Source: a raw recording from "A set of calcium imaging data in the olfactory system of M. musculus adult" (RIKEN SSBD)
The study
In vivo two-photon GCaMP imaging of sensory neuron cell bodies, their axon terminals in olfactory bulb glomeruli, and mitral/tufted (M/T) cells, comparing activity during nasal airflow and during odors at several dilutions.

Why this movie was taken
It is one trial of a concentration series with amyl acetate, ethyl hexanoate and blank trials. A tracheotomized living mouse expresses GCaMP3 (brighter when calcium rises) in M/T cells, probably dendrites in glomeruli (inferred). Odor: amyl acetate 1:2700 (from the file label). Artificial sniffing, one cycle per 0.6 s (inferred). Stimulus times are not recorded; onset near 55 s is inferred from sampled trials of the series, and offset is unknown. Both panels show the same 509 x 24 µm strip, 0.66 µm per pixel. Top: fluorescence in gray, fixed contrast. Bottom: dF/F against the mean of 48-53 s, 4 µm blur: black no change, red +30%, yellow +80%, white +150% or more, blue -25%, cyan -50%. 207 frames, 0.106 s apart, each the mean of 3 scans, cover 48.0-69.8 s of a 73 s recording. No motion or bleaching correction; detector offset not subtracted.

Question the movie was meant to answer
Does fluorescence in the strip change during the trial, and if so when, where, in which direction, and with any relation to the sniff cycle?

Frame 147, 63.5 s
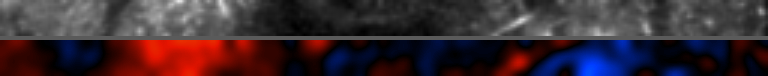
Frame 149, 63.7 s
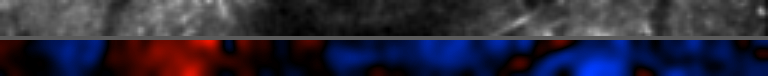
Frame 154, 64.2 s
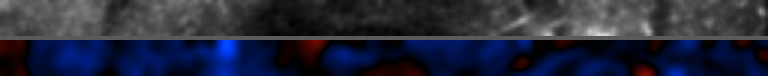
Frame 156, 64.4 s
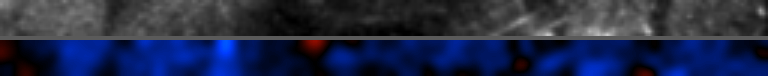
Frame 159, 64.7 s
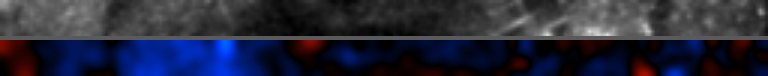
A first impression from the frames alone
After excitation, calcium decays straight to a new floor about 20% below the pre-odor level, with sniff pulses and mottled texture nearly gone for more than 5 s. Seen: the notes give about +50% at 63.0 s, +23% at 63.5 s, baseline at 64.0 s, -13% at 64.4 s, -18% at 64.9 s and about -20% from 66.4 s to the end. This looks like one smooth relaxation to a reset floor, not a return to baseline followed by a separate dip. Pulses fall from about 6% to 1%, and the bright puncta and processes that gave this region its texture before the odor fade into a smooth field. The outermost far-end tufts, once at +60%, return to baseline and show no such state. Established: GCaMP3 decay is far shorter than 5 s, and simple attenuation or bleaching would keep the relative pulse size. Inference: the resting signal contained an airflow-driven or tonic part that is switched off, so these dendrites become temporarily unresponsive to airflow after prolonged odor drive. A similar undershoot follows amyl acetate 1:300, and ethyl hexanoate leaves one in the glomerulus it excites, which suggests a glomerulus-specific after-effect.

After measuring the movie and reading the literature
Strongly odor-driven glomerulus falls quiet after the odor
In one mouse, a patch of smell-processing circuitry strongly excited by one odor then sat below its resting calcium level with weakened sniff-by-sniff pulses for at least five seconds, but only half of the comparable strong excitations in this field ended that way.

First, what could not be tested: axial focus (no stack or second channel), the cause (no sensory terminals, drugs or electrophysiology), odor offset (not recorded), and other animals. One test went against a general claim: only 4 of 8 strongly excited region-trials ended below baseline with reduced pulses.

Mitral and tufted dendrites here pulse with each artificial sniff even without odor. In amyl acetate 1:2700 the tufts between the dark gap and the dim stretch rise to +51%, then fall with a time constant near 0.55 s to -20%, which lasts to the end of the movie. All 27 tiles of the region share the drop. Relative pulse size falls to 0.27 of its pre-odor value, outside the 0.76-1.26 range of split baselines. Puncta lose more than half their contrast but keep their pattern. Weak pulses remain at the pre-odor phase and grow, so airflow responses are weakened, not lost.

The state follows odor and place. After amyl acetate this region stays low in 2 of 2 trials and the right glomerulus recovers; after ethyl hexanoate the right glomerulus stays low in 2 of 2 and this region recovers. No blank region shows both signs, 0 of 7. The right-hand floors are shallow, barely past resting troughs, so the strong form rests on one region in two trials.

Against the first interpretation: the far end was driven as high as this region and shows no floor, and a process stays bright after odor. The stronger amyl acetate gives a shallower floor reached in two steps. Ethyl hexanoate 1:300 produces a similar quiet state here without prior excitation, so the floor resembles ordinary suppression rather than a special reset.

Data handling is an unlikely cause. Averaging three scans gives 9.4 frames per second, enough for a 1.67 Hz rhythm. The strip is one narrow plane, so it samples part of each glomerulus. Gray percentages are inflated by an unknown black level, but the drop is also in the color panel, and the same processing gives full pulses in neighbours. Lateral shifts of 1 px change the signal by at most 1.1%. The movie stops at 69.8 s, so recovery is not seen.

The nearest opened paper links M/T suppression during odor to reduced glutamate (PMC8059884). What is left as new is the post-odor weakening of sniff pulses in some excited glomeruli. Sensory adaptation and local M/T inhibition remain equally good causes. The probable source paper and Patterson 2013 could not be opened and may already show this.

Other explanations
1. Focus drift (about 8%). Shifts up to 0.9 px were measured, so drift exists. Simulated in-plane shifts up to 1 px change T by at most 1.1%, against -35% in gray, so lateral shift is rejected. Axial shift cannot be tested: no stack or second channel. Against it: rt and rr regain mean, texture and pulses in the same frames, and the affected region switches with odor.

2. Bleaching (under 2%). In the later-numbered blank, T is brighter (F0 0.298 against 0.261) with full pulses, if file number is trial order. Uniform bleaching preserves relative pulses.

3. Blood absorption (about 5% as main cause). Local vessel dilation could dim the right glomerulus, but plain attenuation preserves relative pulse size, which fell to 0.27. A partial contribution is possible; no test available.

4. Lingering odor with ordinary lateral inhibition (about 15%). For: EH suppresses T to a similar state. Against: rt and rr, suppressed by AA, recover while T stays low. Odor offset time is unknown, so not excluded.

5. Valve or clean-air effect (under 5% for T). The blank itself drives left (+35% then -11%) and dim regions (color); T in the blank is -1.2% with pulse ratio 1.04.

6. Indicator undershoot or buffering (about 5%). The far end was driven about as high (+53%, color, peak 1 s) as T (+54%) with no floor.

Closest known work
Nearest opened:
- PMC8059884 (passages): M/T suppression usually goes with reduced glutamate, with sensory adaptation among the causes offered. Same: calcium below baseline from less drive. Differs: measured during odor. Left as new: a seconds-long loss of sniff pulses after odor in some excited glomeruli.
Also opened in passages:
- PMC13116878: airflow contributes to basal glomerular activity, which can decrease. No seconds-long post-odor floor in the passages read.
- PMC4585128: after prolonged odor (30 s in the abstract), glomerular odor responses fall but nerve stimulation still works, so adaptation is peripheral. Tests odor responses, not airflow pulses.
- PMC11908152: more suppression in M/T glomeruli at higher concentration; no hit for undershoot or offset.
- PMC5719977: M/T GCaMP3 adaptation to continuous odor.
- PMC3610170: M/T responses as summed, habituating sniff transients.
- PMC6597857: M/T suppression linked to inhalation, including clean air.
- PMC4672005: M/T adaptation to odor; read only for offset and suppression.
- PMC8275716: opened, no match for my terms.
Not openable: PMC3761593, Patterson 2013, 'persist as an odor afterimage' (title). It may already cover this.

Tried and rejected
- 'Strong excitation always leaves a floor': rejected, 4 of 8.
- Floor depth set by total excitation: rejected; AA 1:300 is shallower than 1:2700, and rt, driven to about +100%, has shallower floors than T, driven to +54%.
- One smooth relaxation in every trial: rejected by AA 1:300.
- Complete loss of airflow response: rejected.
- Pulse loss as a sign specific to the floor: rejected; left tufts and process in AA 1:300 lose relative pulses (0.65, 0.45) while above baseline. For these a raised mean can lower the ratio.
- Phase reversal as a general mark of excitation: rejected; +155 and +166 degrees in T, but -66 and -67 in rt.
- Texture loss as a focus sign: not supported.
- In-plane shift as cause: rejected, at most 1.1%.
- Left tufts as a clean second example: set aside, the blank makes a dip there too.
- Literature: ten searches returned no open paper showing this measurement; they match titles and abstracts only.

